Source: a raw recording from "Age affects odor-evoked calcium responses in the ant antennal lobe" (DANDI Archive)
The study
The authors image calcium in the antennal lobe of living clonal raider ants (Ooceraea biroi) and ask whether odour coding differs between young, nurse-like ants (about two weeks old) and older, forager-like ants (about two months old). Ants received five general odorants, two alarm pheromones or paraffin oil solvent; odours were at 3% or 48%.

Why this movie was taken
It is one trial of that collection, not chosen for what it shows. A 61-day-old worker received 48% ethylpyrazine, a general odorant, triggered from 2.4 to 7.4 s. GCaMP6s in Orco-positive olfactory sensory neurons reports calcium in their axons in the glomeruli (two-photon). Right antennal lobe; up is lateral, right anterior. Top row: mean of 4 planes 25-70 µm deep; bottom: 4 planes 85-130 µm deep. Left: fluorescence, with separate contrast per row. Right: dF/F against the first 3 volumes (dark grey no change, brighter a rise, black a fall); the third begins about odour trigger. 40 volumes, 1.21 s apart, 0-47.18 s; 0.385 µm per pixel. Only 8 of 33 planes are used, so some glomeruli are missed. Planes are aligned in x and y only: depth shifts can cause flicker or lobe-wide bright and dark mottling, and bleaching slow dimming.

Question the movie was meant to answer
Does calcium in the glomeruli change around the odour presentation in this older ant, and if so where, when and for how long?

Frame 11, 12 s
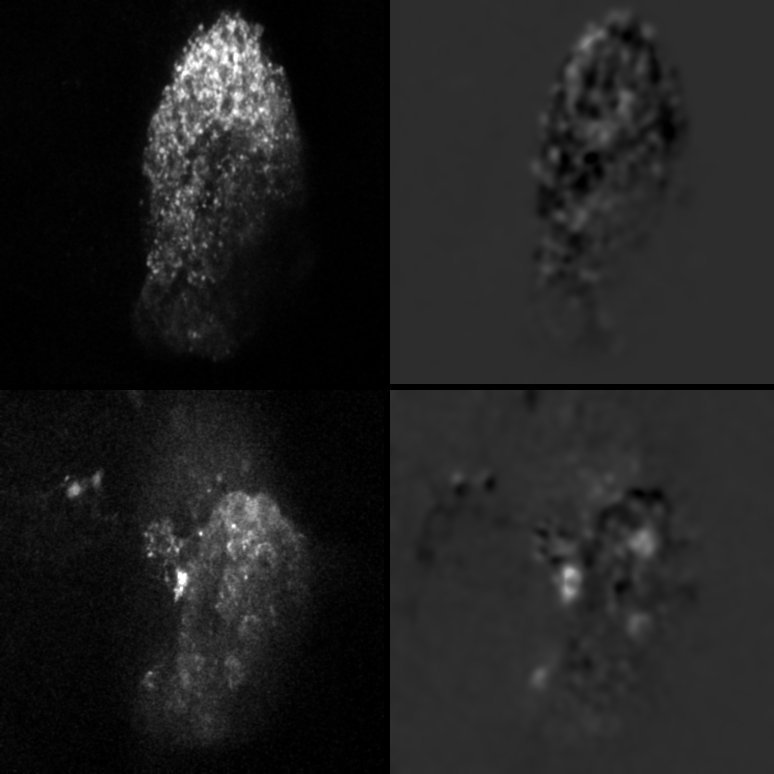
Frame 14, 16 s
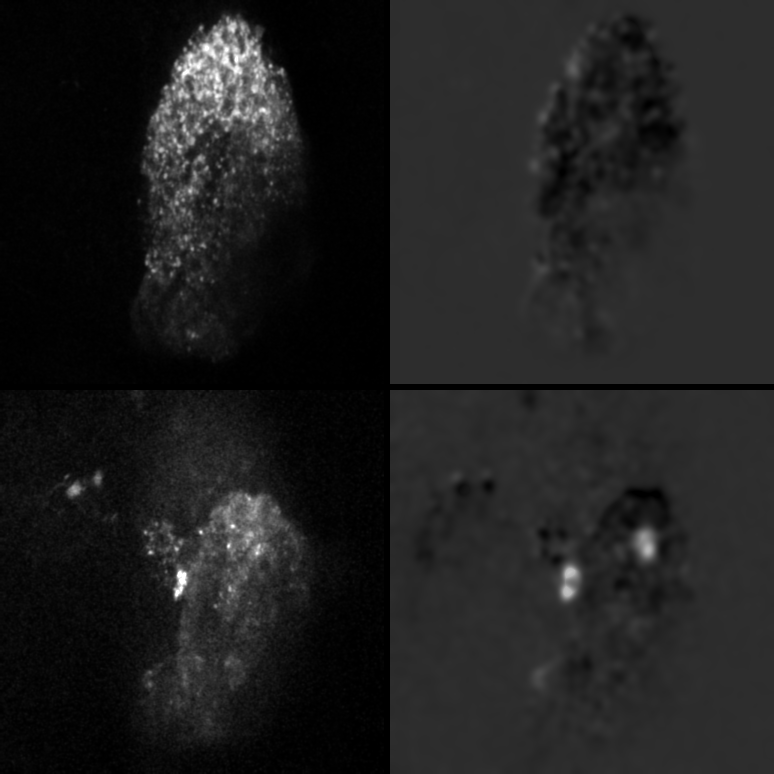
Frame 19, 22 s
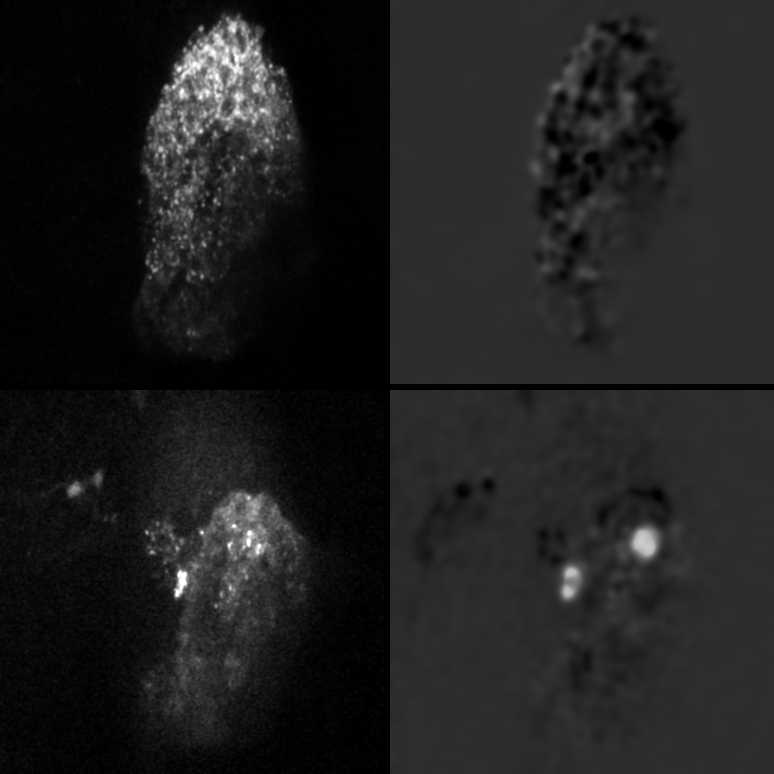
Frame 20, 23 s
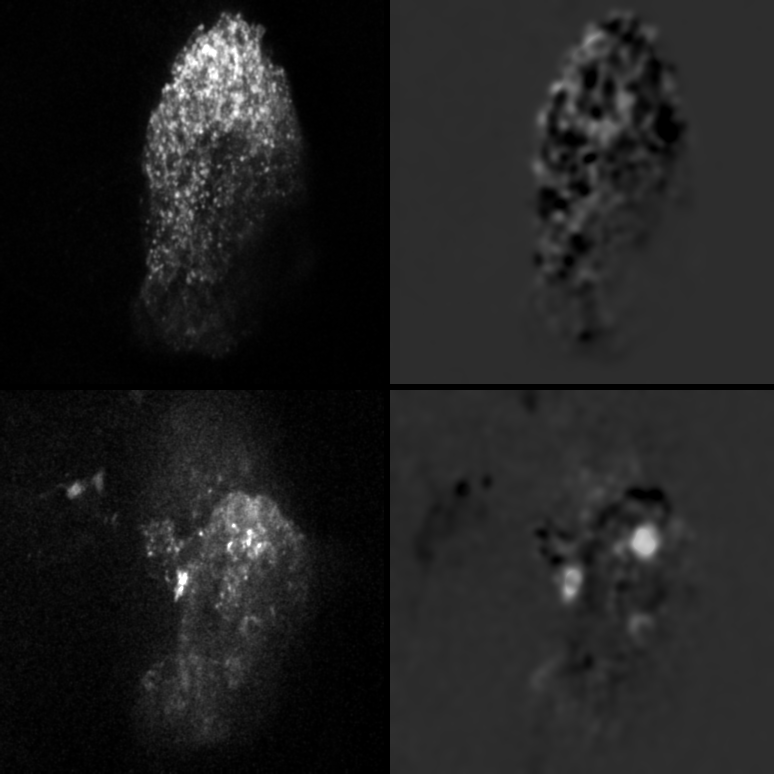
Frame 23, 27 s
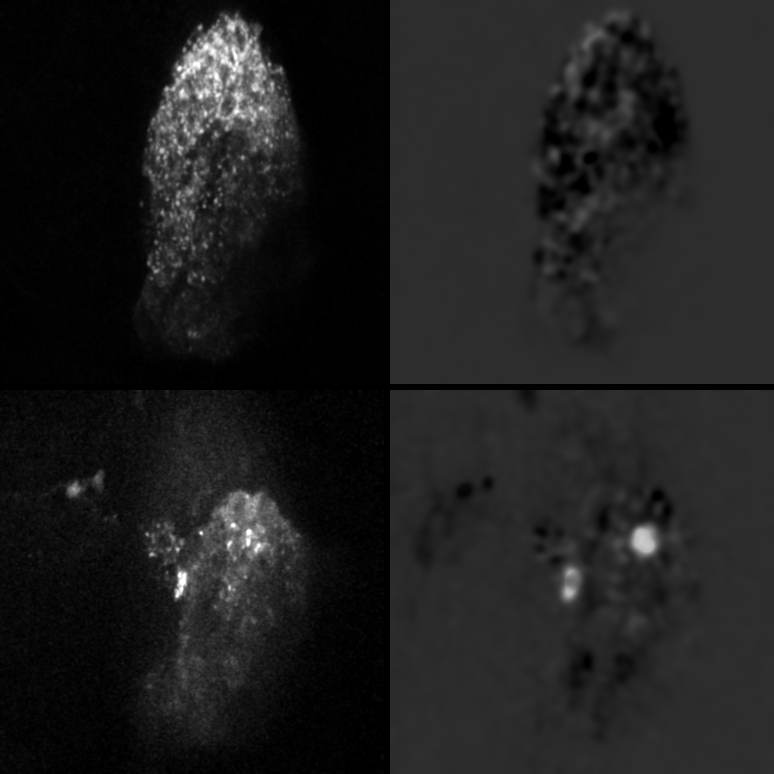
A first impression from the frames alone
The lateral terminals gain calcium for about 15 s after the valve closes and still hold it at about 40 s. Seen: the patch is faint at 8 s, distinct at 10 s, grows to about 22 s, stays near a plateau to 39 s and is still bright at 47 s. Resting-bright puncta there also brighten in the fluorescence and stay bright. Known: GCaMP6s decay alone should not last this long. Inference: receptor firing continues, odorant lingers in the sensilla, or the terminals hold calcium themselves. The earlier notes say a second ethylpyrazine trial in this ant repeats the persistence, which makes it more than a chance event. The partial drop at 41 s, when the tissue returned, shows that depth adds to the plateau.

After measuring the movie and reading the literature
One smell patch stays lit after odour ends
In an older clonal raider ant, one small odour-processing unit kept brightening after a strong five-second puff and was still bright at the end of the recording in both ethylpyrazine trials examined; the cause is untested, and long after-responses of this kind are already known in fruit flies.

Tests that would decide the mechanism could not be run: no 33-plane stack, solvent, low-dose or young-ant ethylpyrazine movie, and no record of odour or firing.

What is seen: a compact site in the deep lateral lobe of this 61-day-old ant brightens after 48% ethylpyrazine and does not recover within the recording. It is flat to 7.3 s, reaches 0.5 dF/F by 13 s and 1.25 by 22 s, then stays at 1.15-1.40 to 40 s and is 1.12 at 47 s. No site outside the patch and medial cluster exceeds 0.12 on the plateau. The first reader's description is right.

The brain moves in depth and the row averages four planes 15 um apart, so movement alone can bring new puncta into view. Three measurements point that way: surrounding tissue drifts with the patch (r 0.87), the patch's puncta pattern changes, and a one-component correction cuts the plateau to 0.65-1.05. Yet when a late frame is paired with the pre-odour frame whose surroundings look most alike, the patch still differs: 1.09 against -0.03 for frames 39 and 5. Depth changes the size and perhaps makes part of the 18-22 s step, but probably not the signal.

After registration the same position responds in the ant's other ethylpyrazine trial, with 64% of its peak left and well-matched surroundings. So persistence that passes the depth test is 2 of 2 trials in one ant. A second ant looks alike, but its late part is depth-confounded; a third shows only a weak rise that ends, with heavy motion. The half-rise is 10.9 s in the repeat and 19.4 s here, so slow growth is not a fixed trait.

The Methods state a 3 s delay before 5 s of odour, and the quickest sites start at about 6 s. Growth after odour offset is then about 11-14 s, not 15 s (inference).

Why it persists is untested. Indicator decay cannot explain continued growth; residual odorant at this dose is the simplest account. A medial pair rises by 7 s and seems to fade, which might suggest site-specific calcium retention, but it rebounds with the 41 s depth shift and ends at 64% of peak, so this support is weak.

The paper describes slower decline only for 3-hexanone in one glomerulus. Its peak window would register this patch at 0.44 and miss the later rise. The nearest known result is Drosophila: 5 s odours give axon-terminal calcium lasting about 40-90 s with a delayed store-dependent part. What is left as new is an ant example, useful as a caution for peak windows and inter-trial intervals.

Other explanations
1. Depth shift alone (about 12%). For: surround PC1 r 0.87, changed puncta pattern, 41 s drop with tissue movement, planes 15 um apart. Against: depth-matched frames, the same-ant repeat, null sites flat.
2. Terminals hold calcium on their own, e.g. store release or slow extrusion (about 20% as main cause of persistence). For: the medial pair reaches 90% by 7.3 s and is about 0.17 at 39 s while the patch holds 1.2-1.3; fly precedent in PMC3226658. Against: the medial pair jumps back to about 0.45-0.55 at 41-42 s with the depth shift and ends at 64% of its peak, so its apparent decay is partly depth and the contrast between sites is weak. Receptor affinity could also explain it. No firing or odour record.
3. GCaMP6s decay alone (under 5%). It cannot give continued growth for 10 s (established knowledge); the young ant's pheromone site falls to 12% by the end.
4. Odour lingering in the rig or vial line: this is a form of the favoured residual-odorant account. For: long signals in 2 ants. Against it being common to all odours: propionic acid and pheromone sites decay further, though they differ in odour, dose, site or ant.
5. Response to air or solvent: not excluded by these movies. Methods say paraffin oil was tested first in every ant with constant baseline.

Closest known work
Nearest: PMC3226658 (opened at passages): Drosophila sensory axon terminals, 5 s odour, aequorin; first-application responses of about 40-90 s with a delayed store-dependent second component. Same compartment, pulse length and duration scale. Left as new: only that a single clonal raider ant glomerulus does something similar to 48% ethylpyrazine, with cause untested.
PMC5960692 (opened at passages): Drosophila axon calcium responses classed on, off and prolonged after a 10 s odour. Same class; different species and analysis.
PMC4994068 (opened at passages): intense odour pulses cause sustained post-pulse firing in fly sensory neurons, sharpened at terminals by GABA. Supports a dose explanation; seconds, and voltage.
PMC6581506 (opened at passages): fly axon-terminal calcium stays sustained during long stimulation while firing adapts. Mostly during the stimulus.
PMC11265976 (opened): source paper; slower decline for 3-hexanone in PG_b of old ants, not this.
PMC13733831 (opened, abstract only): spontaneous OSN activity in clonal raider ant pupae; not odour after-responses.
The lab's earlier clonal raider ant imaging paper (ref. 18 of the source) was not found by search and could already show this.

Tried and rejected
- Depth motion as the whole cause: judged unlikely from matched-surround frames and the same-ant repeat, not formally excluded.
- Lobe-wide gain, bleaching or saturation: ring, deep lobe and null sites are flat.
- Projection or averaging: the bottom row is a mean of 4 planes 15 um apart and unaligned in depth, so movement can bring unsampled puncta into view; it could produce part of the step and plateau. The dF/F panel's smoothing and compression were bypassed by using the intensity panel. All 40 volumes are shown, so no frames are missing.
- Propionic acid as the very same site: registered centroid is about 13 px (5 um) away, a neighbour or partly shared glomerulus; not settled.
- Carry-over: the medial cluster's resting level relative to the lobe is higher (3.1-3.5 against 2.1) in the two other same-ant movies, where it does not respond. Suggestive only; trial order unavailable. The lateral patch has no raised baseline (patch/ring 0.88-1.15). This also means the medial cluster's response here did not repeat in the other ethylpyrazine trial.
- Linear depth correction was fitted on the plateau only; earlier frames are extrapolated, so it is a bound, not proof.

